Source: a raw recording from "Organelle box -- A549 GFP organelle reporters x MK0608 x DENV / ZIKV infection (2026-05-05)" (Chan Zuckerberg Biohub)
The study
Live A549 human lung adenocarcinoma cells, each well carrying one GFP organelle marker (SEC61B, TOMM20 or G3BP1) and one mCherry virus reporter, are filmed with no infection or with DENV or ZIKV, with MK0608 (an inhibitor of viral genome replication) or its solvent DMSO.

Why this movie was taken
It is one of 16 fields of the uninfected, DMSO (vehicle) condition with this marker; the same marker was also filmed uninfected with 30 µM MK-0608. Fields may overlap and are not independent replicates. Nobody chose it for what it shows. Top left: GFP-SEC61B, marking endoplasmic reticulum (maximum projection, perhaps not the cells' whole depth). Top right: label-free phase, one plane. Bottom left: mCherry pAL40, a DENV infection sensor; from general knowledge, such sensors are anchored in the endoplasmic reticulum and enter the nucleus once viral protease cuts them. Bottom right: merge, GFP green, mCherry magenta. Spinning-disk confocal, 0.353 µm per pixel. Only 4 frames, at 0, 6, 12 and 18 h after the first; cells can move, divide or detach unseen between them. Fluorescence is reduced in size, gamma 0.7, fixed contrast; bright parts can saturate. No correction for bleaching, drift or focus.

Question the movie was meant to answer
Without virus or antiviral, how do the cells, the SEC61B signal and the sensor look, and does anything change over 18 h?

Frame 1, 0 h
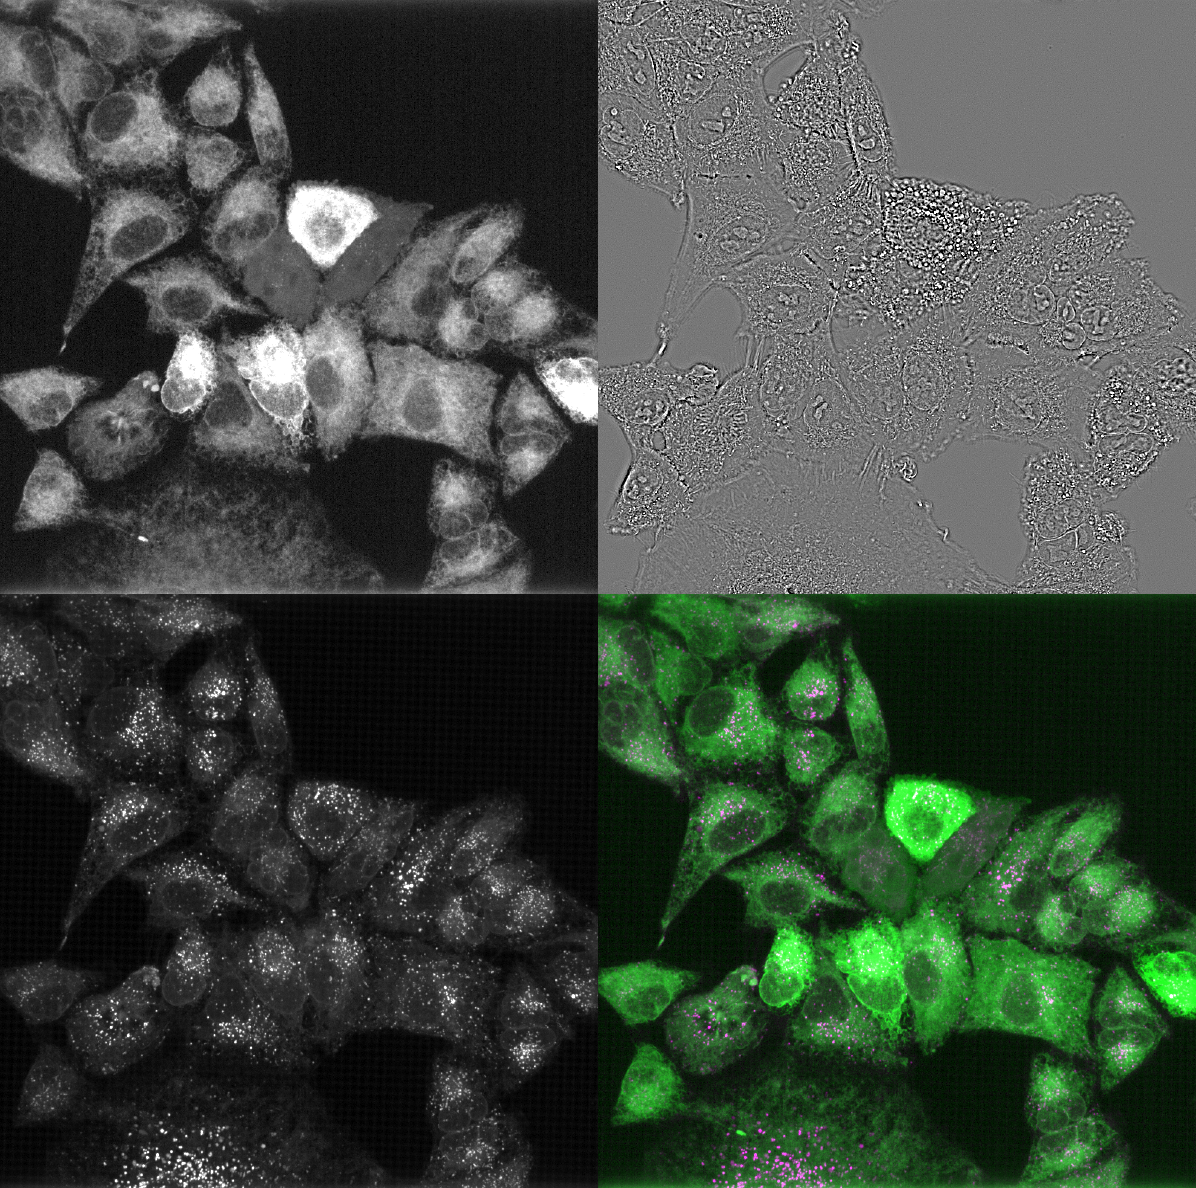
These A549 cells are growing as an uninfected, vehicle-treated epithelial colony, the baseline against which dengue or Zika effects would be judged. SEC61B belongs to the translocon, through which new proteins enter the endoplasmic reticulum (ER), so the GFP fusion outlines the ER: dense around the nucleus, continuous with the nuclear envelope, and loosening into a fine network at cell margins. Flaviviruses replicate on remodelled ER membranes. The sensor should stay anchored there unless viral protease releases its mCherry to the nucleus, and no protease is expected here.

The colony is attached and cycling, with open substrate to spread into. Most cells are flat and in interphase, with clear nucleoli, but one near the giant cell has no nuclear outline. Its phase image shows a rosette of short condensed chromosomes, and its ER runs in radial streaks at the rosette's centre, probably along spindle microtubules, so it looks like prometaphase. SEC61B level varies greatly: a few cells saturate, probably from uneven transgene expression, while two neighbours of the brightest carry weak, even GFP without a dark nucleus. The sensor does outline lobed nuclei in both, so their GFP is probably soluble and not ER-anchored. One very large, thin cell spreads its ER widely.

The sensor gives a faint ER-like haze and nuclear rims, with no obvious nuclear filling. Its brightest signal is in puncta, often clustered beside nuclei; these are probably lysosomes or endosomes accumulating mCherry, which resists lysosomal proteases (PMC10085801), though aggregates are possible. The next 18 h test how stable this is.

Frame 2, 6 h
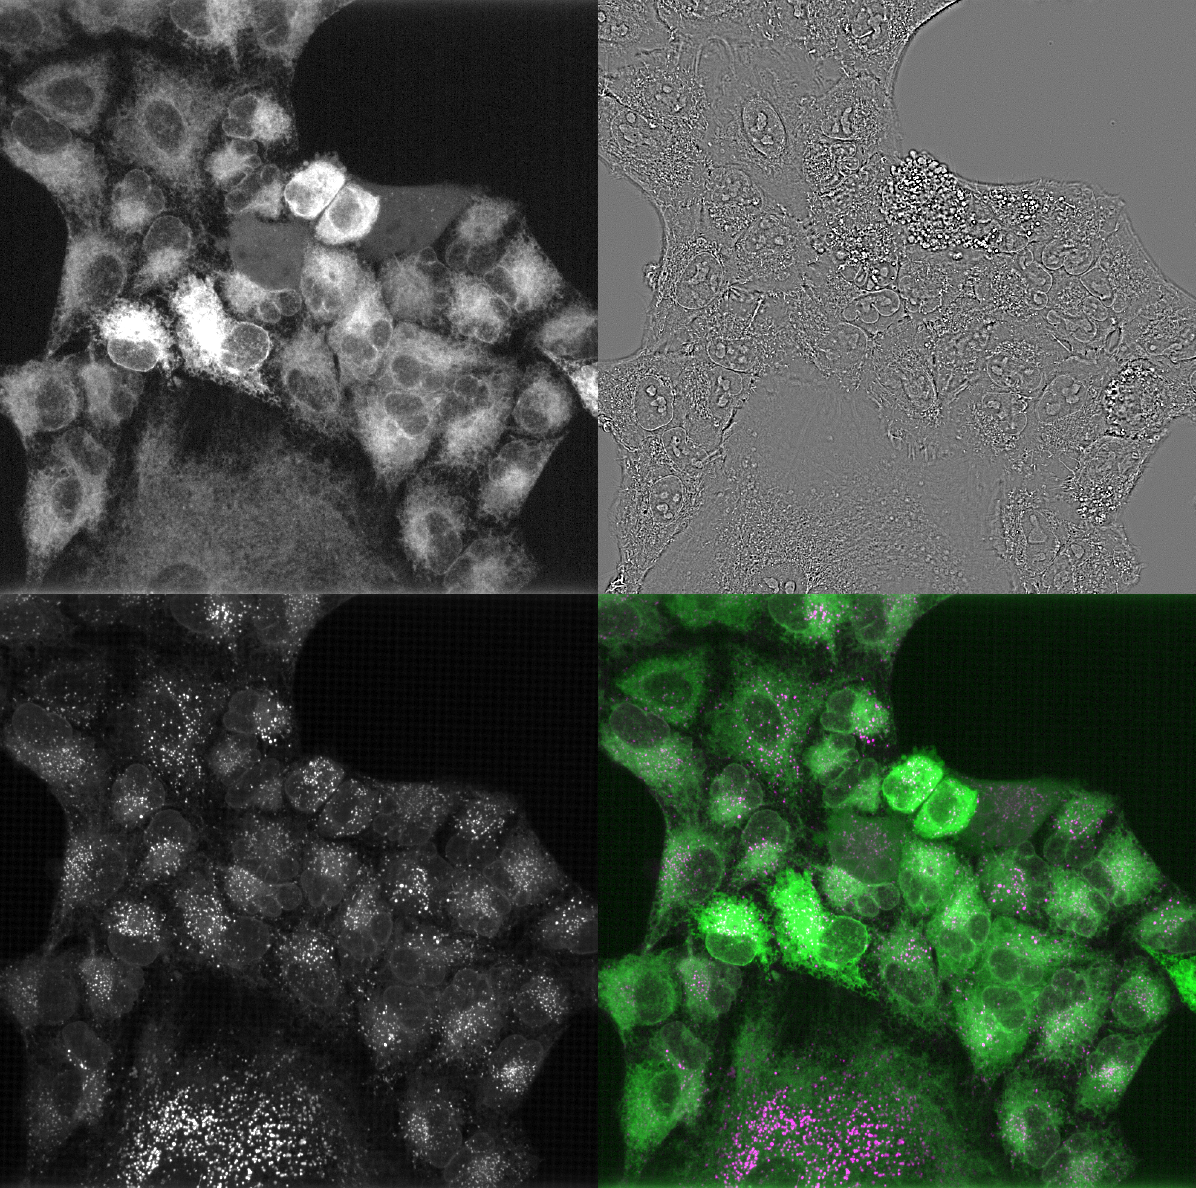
The colony keeps growing and knitting together: the gaps enclosed between cells have closed, taking bare substrate from about 28% to 20% of the field, and smooth, inward-curving margins now face what remains open. Edges like these usually reflect contractile actin and cell-cell tension, which are not labelled here. The prometaphase cell has left mitosis unseen, with only interphase cells near its place. The brightest SEC61B cell has probably divided too, because two similar bright cells sit where it was, in the patch of coarse granules (perhaps lipid droplets or lamellar bodies) that it carried. Together they cover about the mother's area, roughly 570 against 600 µm², as expected of one cell cut in two. Sharing the ER need not dim it, and the mother was saturated, so their slight dimming says little. The two evenly weak cells persist beside them, so that state looks stable.

In more cells than at 0 h the ER is now gathered on one side of the nucleus, with several nuclei strongly lobed or in clustered lobes. Crowding or faulty division could explain this, and virus need not be involved. The giant cell extends further into view and shows many more puncta, partly because more of it is in frame. The sensor still outlines nuclei, and the diffuse signal over them stays about as weak as the surrounding haze, consistent with no protease activity.

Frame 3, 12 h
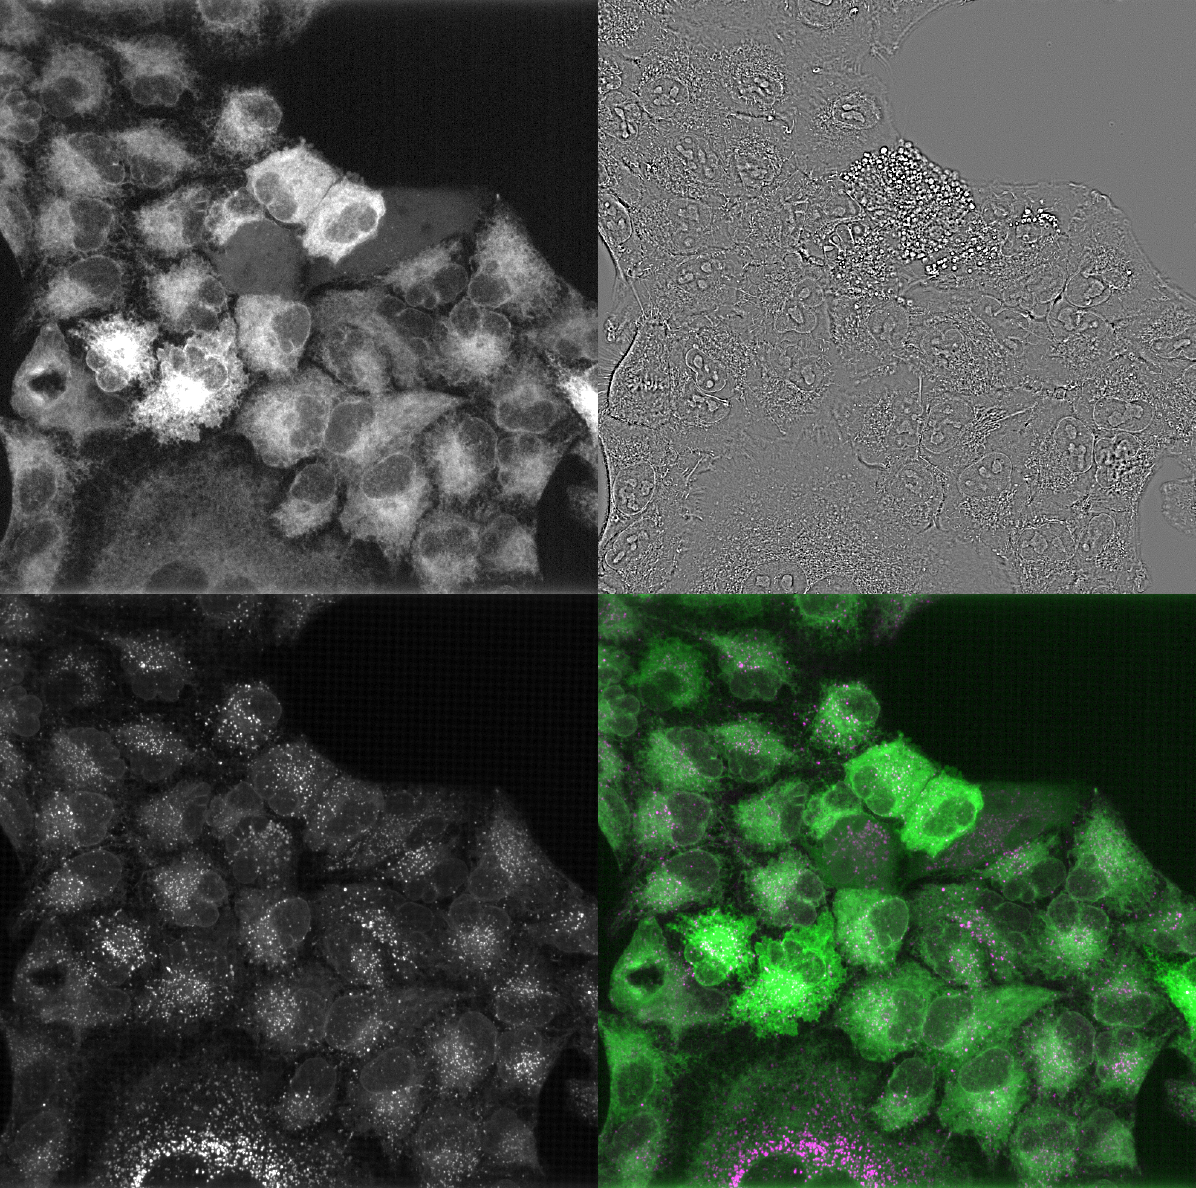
The colony is still proliferating and spreading. Cells now fill most of the gap on its left side, and one cell there is in mitosis: its sharply dark, ragged core excludes both the ER and the sensor, has no nuclear rim, and contains in phase a row of short condensed chromosomes lined up as a metaphase-like plate. In other human cells the spindle likewise works inside a zone largely free of membranes, with ER packed around it (PMC9066052). This cell stays fairly spread while it divides. The bright sister pair has flattened: together they cover about half as much area again as at 6 h and are dimmer, with their granules spread out, as expected of daughters re-spreading after division, and thinning alone could explain part of the dimming.

The two other strongest SEC61B cells in full view had smooth, oval nuclei at 6 h and now have lobed nuclei, with their ER still massed to one side. Neither has visibly become two cells, so interphase reshaping or failed division both fit. The giant cell appears to hold at least two nuclei, suggesting polyploidy, and its puncta have gathered into a perinuclear crescent, their median distance from the nearest visible nucleus falling from about 23 to 14 µm, as lysosomes carried inward on microtubules would. The second nucleus coming into view may account for part of that fall. Nuclei still show no obvious sensor filling.

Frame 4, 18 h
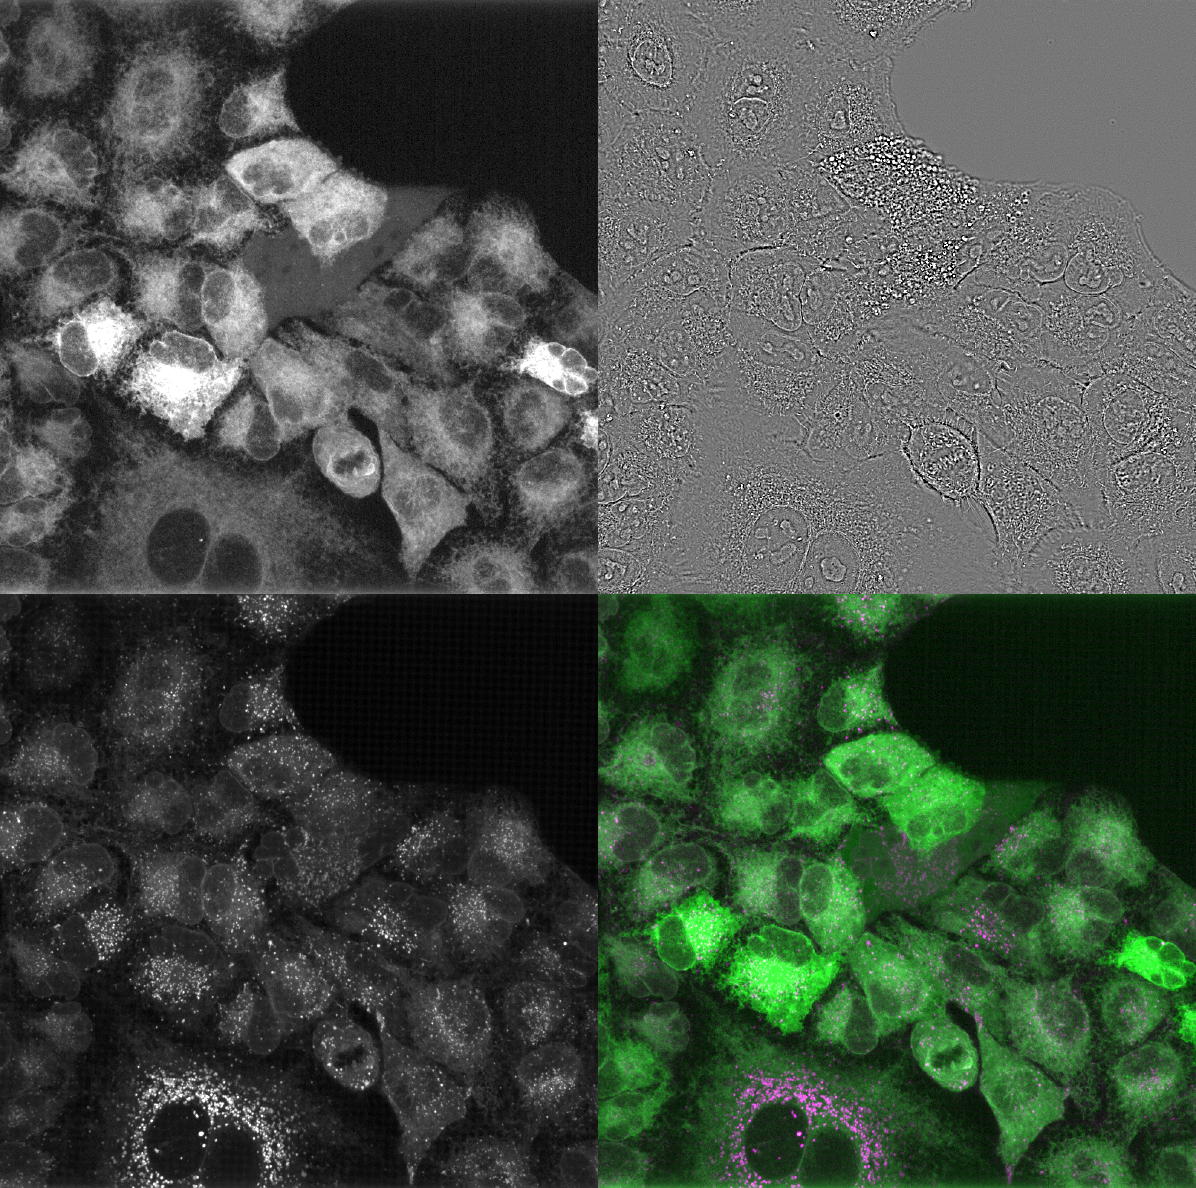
The colony is still cycling at the end of the movie. One cell has rounded up, and a band crossing it excludes both SEC61B and the sensor; with a row of condensed chromosomes in phase, this fits a metaphase plate with the ER cleared from around it. The metaphase cell from 12 h is gone, and two dim interphase cells lie near its place, perhaps its daughters. Neighbours have also closed the gap on the right side of the colony, while the large open area remains.

The two strongest SEC61B cells in full view again have smoother, more oval nuclei, so their 12 h lobing looks like reversible interphase reshaping, and failed division now seems less likely. Lobing itself persists elsewhere, including in another very bright cell coming into view at the edge. The sister pair is dimmer still while spreading further, so thinning is a likely cause; typical SEC61B brightness in the field barely fell after 6 h, which makes bleaching a weaker one. The gap between the two evenly weak cells has gone, and their GFP, about 1.4-fold apart at 6 and 12 h, is now even across both. Mixing of soluble GFP after fusion would do this, although contact or overlap is not excluded.

The giant cell is clearly binucleate, its puncta crowding around both nuclei. Those nuclei stay dark for the sensor, and elsewhere the diffuse signal over nuclei is about as weak as the haze around them, as it was at 6 h: over 18 h these uninfected cells divide and rearrange without a clear protease-like signal.

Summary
SEC61B sits in the ER's protein-entry channel and the uncut sensor should share that membrane, so together they show how uninfected A549 cells arrange the ER as they spread and divide. At 0 h the cells form a patchy colony, with ER dense around nuclei and sparser at margins, and one cell is already in prometaphase. By 6 h the enclosed gaps have closed, smooth inward-curving edges face the open substrate, and the brightest cell has probably divided unseen. Its presumed daughters spread and dim through 12 and 18 h. One cell has a metaphase-like plate at 12 h and another at 18 h, both with the ER cleared from around the chromosomes. The ER often masses on one side of the nucleus, and some nuclei become lobed, then smoother. A giant cell has two clear nuclei at 18 h, with sensor puncta gathered around them. These puncta are probably lysosomes or endosomes holding resistant mCherry. The large open area persists throughout.

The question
Partly answered. All four frames show attached cells with ER-patterned SEC61B of very uneven level (two cells with even GFP excepted), and a sensor that gives a faint ER-like haze, nuclear rims and cytoplasmic puncta. No nucleus obviously fills with sensor, as expected without viral protease: the weak signal over nuclei stays near haze level, although a small nuclear pool could hide in it. In a comparable ER-anchored reporter, mock-infected cells also showed no nuclear rise, while dengue-infected cells did from about 8 h (PMC9640912). Change does occur: bare substrate falls in every interval (about 28, 20, 17 and 15% of the field), cells divide, ER and puncta rearrange, and some bright cells dim, perhaps through thinning or dilution by growth more than bleaching. Virus is not needed for any of this. Two other vehicle fields of the same well and one uninfected MK-0608 field show the same filling-in, one-sided ER, lobed nuclei and sensor puncta. Without an infected or vehicle-free comparison, this cannot show that the sensor works here or that DMSO is inert.

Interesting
First, nuclei become lobed beside massed ER, and the two strongest SEC61B cells in full view go from smooth (6 h) to lobed (12 h) to smoother (18 h). Organelle crowding or cytoskeletal force could indent them; vimentin gathered beside the nucleus drives such lobing in TGFβ-treated A549 cells (PMC11647624). Failed division is less likely. I am moderately sure the change is real, less so of its cause. DNA, lamin and vimentin labels, ten-minute imaging and low-dose nocodazole would test this.

Second, two neighbours keep even, weak GFP with no dark nucleus, although the sensor outlines nuclei inside them, so the GFP and not the nucleus is unusual. They may carry truncated, soluble GFP. By 18 h the gap between them is gone and their levels match, which hints at fusion. The even signal is clear, but its cause and the fusion are guesses. Photobleaching, a membrane label and a GFP immunoblot of the sorted cells would help.

Third, the giant cell's puncta move from scattered (6 h) to perinuclear (12 to 18 h), their median distance from the nearest visible nucleus falling from about 23 to 14 to 9 µm. Inward lysosome transport, perhaps from nutrient stress, is plausible. I am fairly sure of the shift, although the cell was partly out of view earlier, which inflates the first distance if its second nucleus lay just outside. LAMP1 labelling and fresh medium would test it.

